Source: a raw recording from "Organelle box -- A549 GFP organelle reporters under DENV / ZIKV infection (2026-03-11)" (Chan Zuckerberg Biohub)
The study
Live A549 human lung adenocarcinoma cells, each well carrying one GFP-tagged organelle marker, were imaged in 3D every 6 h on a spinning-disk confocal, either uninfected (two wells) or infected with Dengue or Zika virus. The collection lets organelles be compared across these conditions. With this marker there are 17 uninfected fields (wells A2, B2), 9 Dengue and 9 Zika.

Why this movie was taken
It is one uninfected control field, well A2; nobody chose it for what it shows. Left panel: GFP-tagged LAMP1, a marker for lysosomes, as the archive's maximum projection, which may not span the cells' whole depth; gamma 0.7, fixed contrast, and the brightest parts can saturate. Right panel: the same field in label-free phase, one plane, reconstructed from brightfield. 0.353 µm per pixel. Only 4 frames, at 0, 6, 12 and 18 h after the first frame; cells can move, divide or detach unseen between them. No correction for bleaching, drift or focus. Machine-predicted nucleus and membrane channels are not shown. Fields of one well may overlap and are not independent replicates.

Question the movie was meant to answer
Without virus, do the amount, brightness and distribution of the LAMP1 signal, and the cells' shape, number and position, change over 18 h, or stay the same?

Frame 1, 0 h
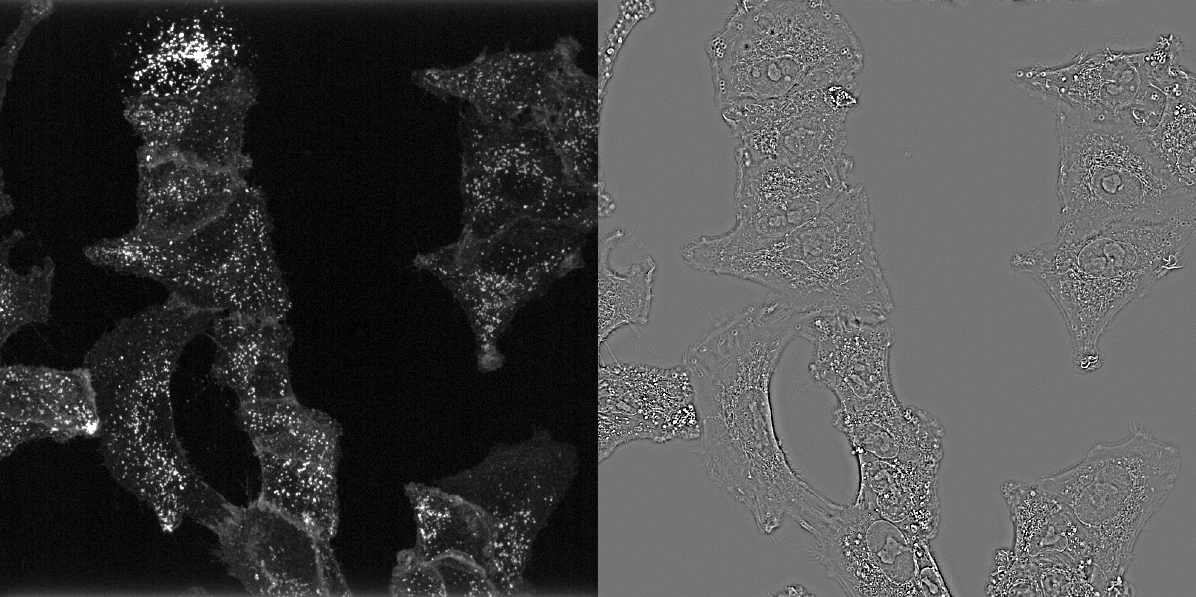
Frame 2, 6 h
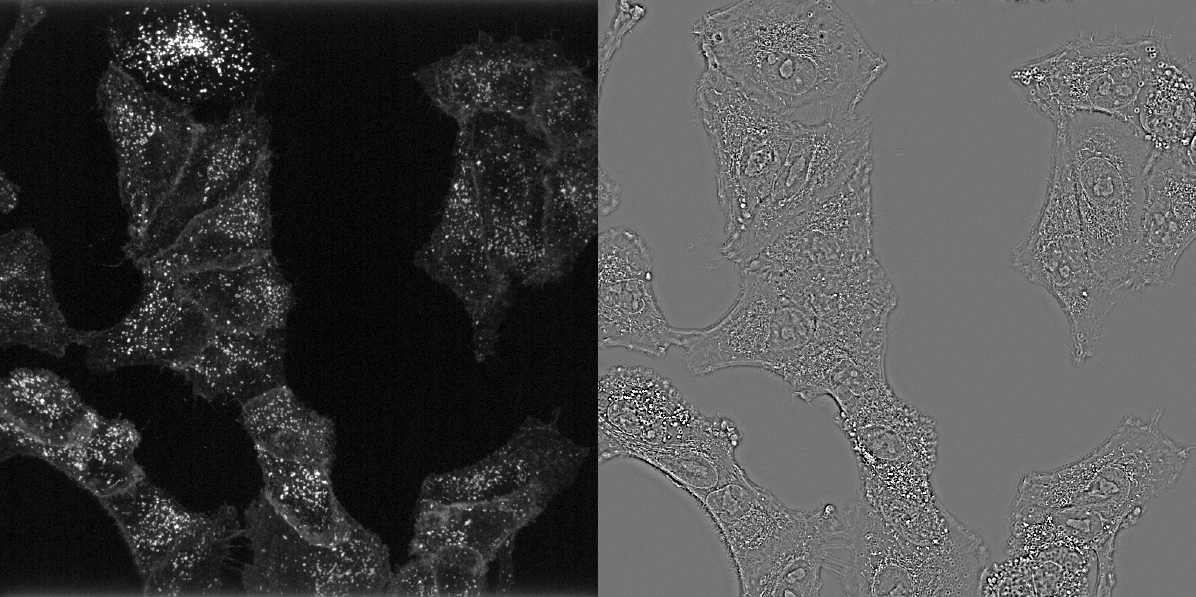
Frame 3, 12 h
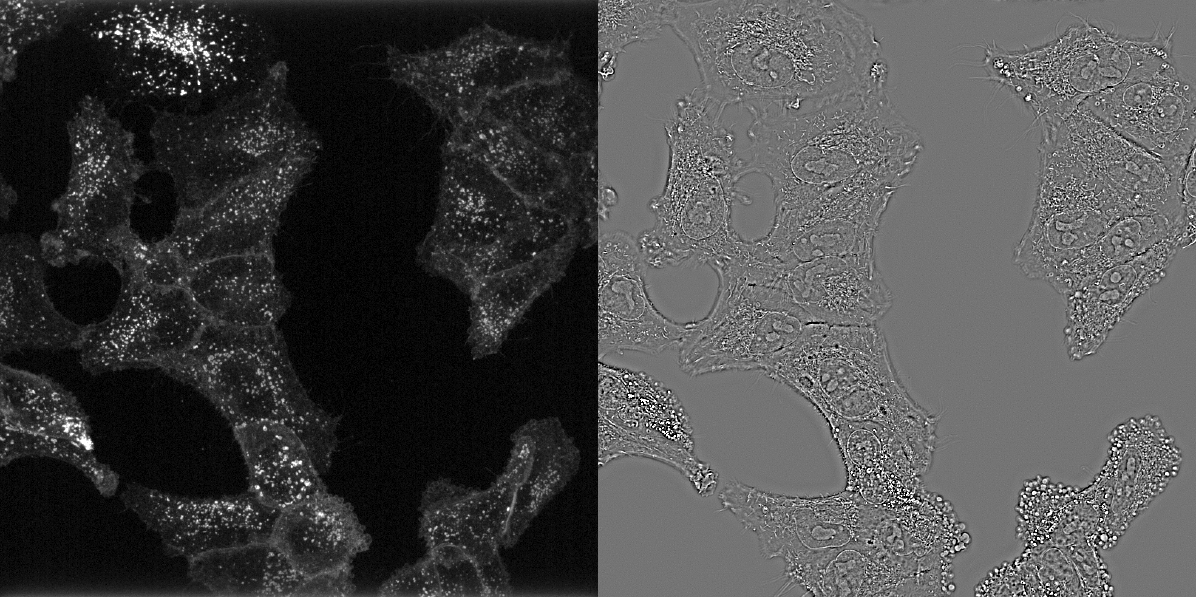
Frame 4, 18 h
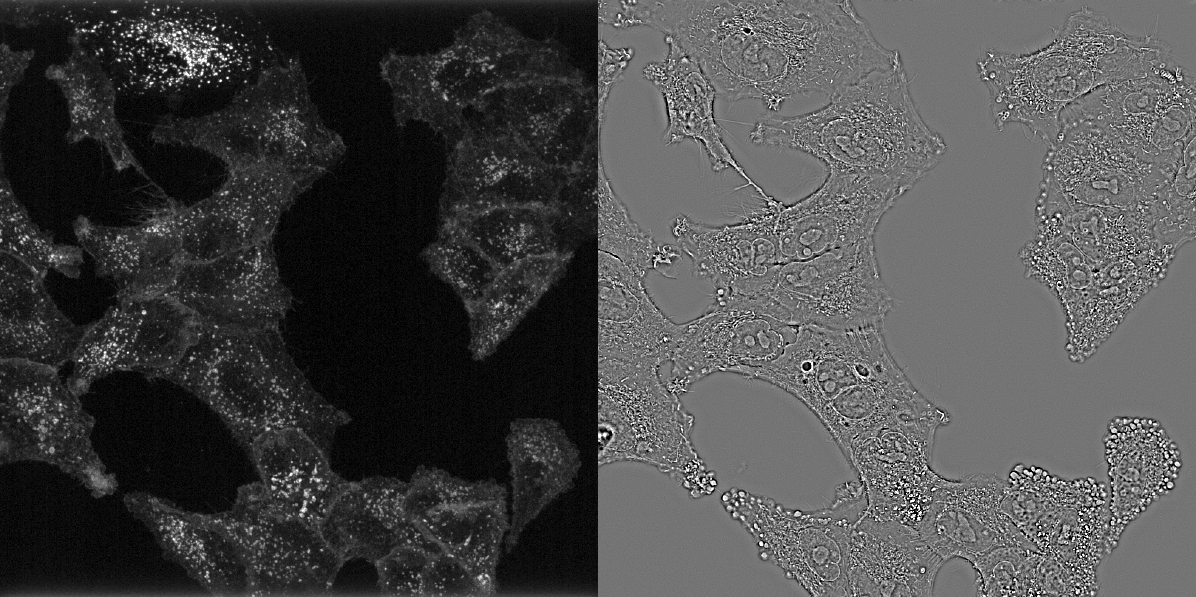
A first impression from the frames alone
A cell with very bright lysosomes and almost no diffuse surface LAMP1, stable for 18 h. Frames: in all four frames this cell has far brighter, crowded puncta, while its flat margin, plain in phase, stays almost as dark as open substrate. Its neighbours show diffuse surface and contact LAMP1. The puncta spread wider with time, and the cell neither rounds nor detaches in any sampled frame. Knowledge: in HeLa cells most new LAMP1 passes over the plasma membrane before endocytosis to lysosomes, so simple overexpression should raise the surface pool. Inference: the cell may route LAMP1 directly to lysosomes or retain it there. It may instead be an untagged or long-arrested cell filled with autofluorescent storage material. A similar cell in the second uninfected well suggests a recurrent minority state.

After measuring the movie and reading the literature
Bright lysosome dots without the usual surface glow
In three of the six fields examined, a rare lung cancer cell has dots several times brighter than its neighbours' labelled lysosomes but very little of their diffuse glow, and the images cannot say whether the dots are the label or natural autofluorescence.

The cause is untested: one green channel cannot separate GFP from autofluorescence, and an untagged or other-marker control was unavailable. What follows is what is seen.

LAMP1 is a lysosomal membrane protein, part of which visits the cell surface. Most A549 cells here show lysosomal dots and a fainter diffuse film that brightens at contacts. One cell at the top of the field differs. Its 400-470 dots have median height 0.64-0.88 on a clipped scale, against 0.12-0.16 elsewhere. Its margin, plain in phase, is close to substrate in 12 of 15 boxes, about 0.005-0.015 above background, with neighbours at about 0.02-0.07. Three boxes are higher, and one neighbour box overlaps. 'Almost no' is better read as several-fold less. Calling the film surface LAMP1 is inference.

Stretching the display does not reveal a hidden film. The projection may omit depth and could lose a thin margin, but flat cells elsewhere keep theirs.

Similar cells or adjacent groups occur in 2 of 5 other movies, both in the second uninfected well, so in 3 of 6 fields. An automatic tile test found the pattern in these three through four frames, but also in the Zika field. Direct measurement there shows diffuse signal throughout most of the bright cell, so the test is not fully specific. A bright cell in uninfected2_8 that keeps film at three of four edge boxes shows that higher expression need not give the pattern; that is one control cell.

The pattern lasts 18 h, but the dots dim by at least 27%, as the rest of the field does (26%); bleaching or focus suffices.

I weakly favour an untagged cell with autofluorescent lysosomes (35-40%): missing film is what it predicts, and the experiment's title suggests dim reporters. Against it, phase shows no special granule mass, the dots look like ordinary lysosomes, they fade, and adjacent groups may be sisters. A variant tag or stray tagged cell (25%) is nearly as good. Altered LAMP1 sorting (about 17%) needs both more lysosomal and less surface protein. Long arrest is not shown.

The nearest paper opened, PMC13193097, describes surface and direct LAMP1 routes and shows that Arl8b loss raises surface LAMP1 in some lines. I found no report of such cells, in a limited search; the record has no paper. What remains new is a description only. Its present use is a warning: in the main field, one cell held 472 of 712 saturated pixels at 0 h, so few cells can dominate a puncta measurement.

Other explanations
1. Genetically different tag, altered fusion, or stray cell of another lysosome-tagged line (about 25%). FOR: explains bright puncta with little film, recurrence, possible sister groups, and fading like GFP. AGAINST: no direct evidence; tagging method not in the record. LC3B, GOLGA2, RPL36 and EDC4 lines would not be expected to give 400-470 puncta without cytosol (knowledge).
2. True LAMP1 sorting or retention difference (about 17%). FOR: surface LAMP1 depends on Arl8b/Rab11a and AP-3 in other lines. AGAINST: needs both more lysosomal and less surface LAMP1; neither route nor surface protein was measured.
3. Endocytosed fluorescent debris (about 5%). FOR: puncta without surface. AGAINST: no source seen; neighbours unaffected.
4. Optical, display or projection artefact (about 8%). The projection may omit part of the depth, so a thin margin could be lost; clipping exaggerates crowding but lowers measured contrast. AGAINST: neighbours and other flat cells keep film, and the state recurs in three fields of two wells.
5. Simple overexpression of the same fusion (about 5%). AGAINST: one control cell only, uninfected2_8 upper left, most of whose edge boxes keep diffuse signal.

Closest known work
Nearest opened: PMC13193097 (passages read; Arl8b and LAMP1 sorting). Same: newly made LAMP1 passes mainly through the plasma membrane with a second direct route; surface LAMP1 varies with sorting and between lines. Differs: knockdown raises surface LAMP1 in other lines. Left as new: only the description of a few unperturbed cells with bright puncta and little film; no mechanism.
PMC11809577 (abstract only; VPS41 and LAMP carriers): direct delivery of LAMPs; no cell minority.
PMC11249248 (abstract only) and PMC5059874 (opening only), a check: lipofuscin as a fluorescent marker of senescent cells, green in the second; no LAMP1-GFP line in the text seen.

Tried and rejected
Box floors in a check were not used for margins: several boxes include empty substrate. The automatic tile test was informative but not specific: it also passed in ZIKV_1 and, as single tiles, in uninfected1_6 (1), DENV_2 (1) and elsewhere in the main field (1 at 6 h). Its ZIKV_1 frame-4 result was truncated. One uninfected2_8 background box (0.059) was on a cell and was re-measured. One uninfected2_0 frame-1 margin box read 0.048, near puncta, so 0 h there is uncertain; in uninfected2_8 margin boxes of 0.047 (0 h) and 0.034 (6 h) also went against a uniformly dark margin. Integrated puncta signal rose slightly (1290, 1319, 1487, 1434), but clipping makes it uninterpretable. Division in the B2 groups was unresolved. Another marker's movie was refused.

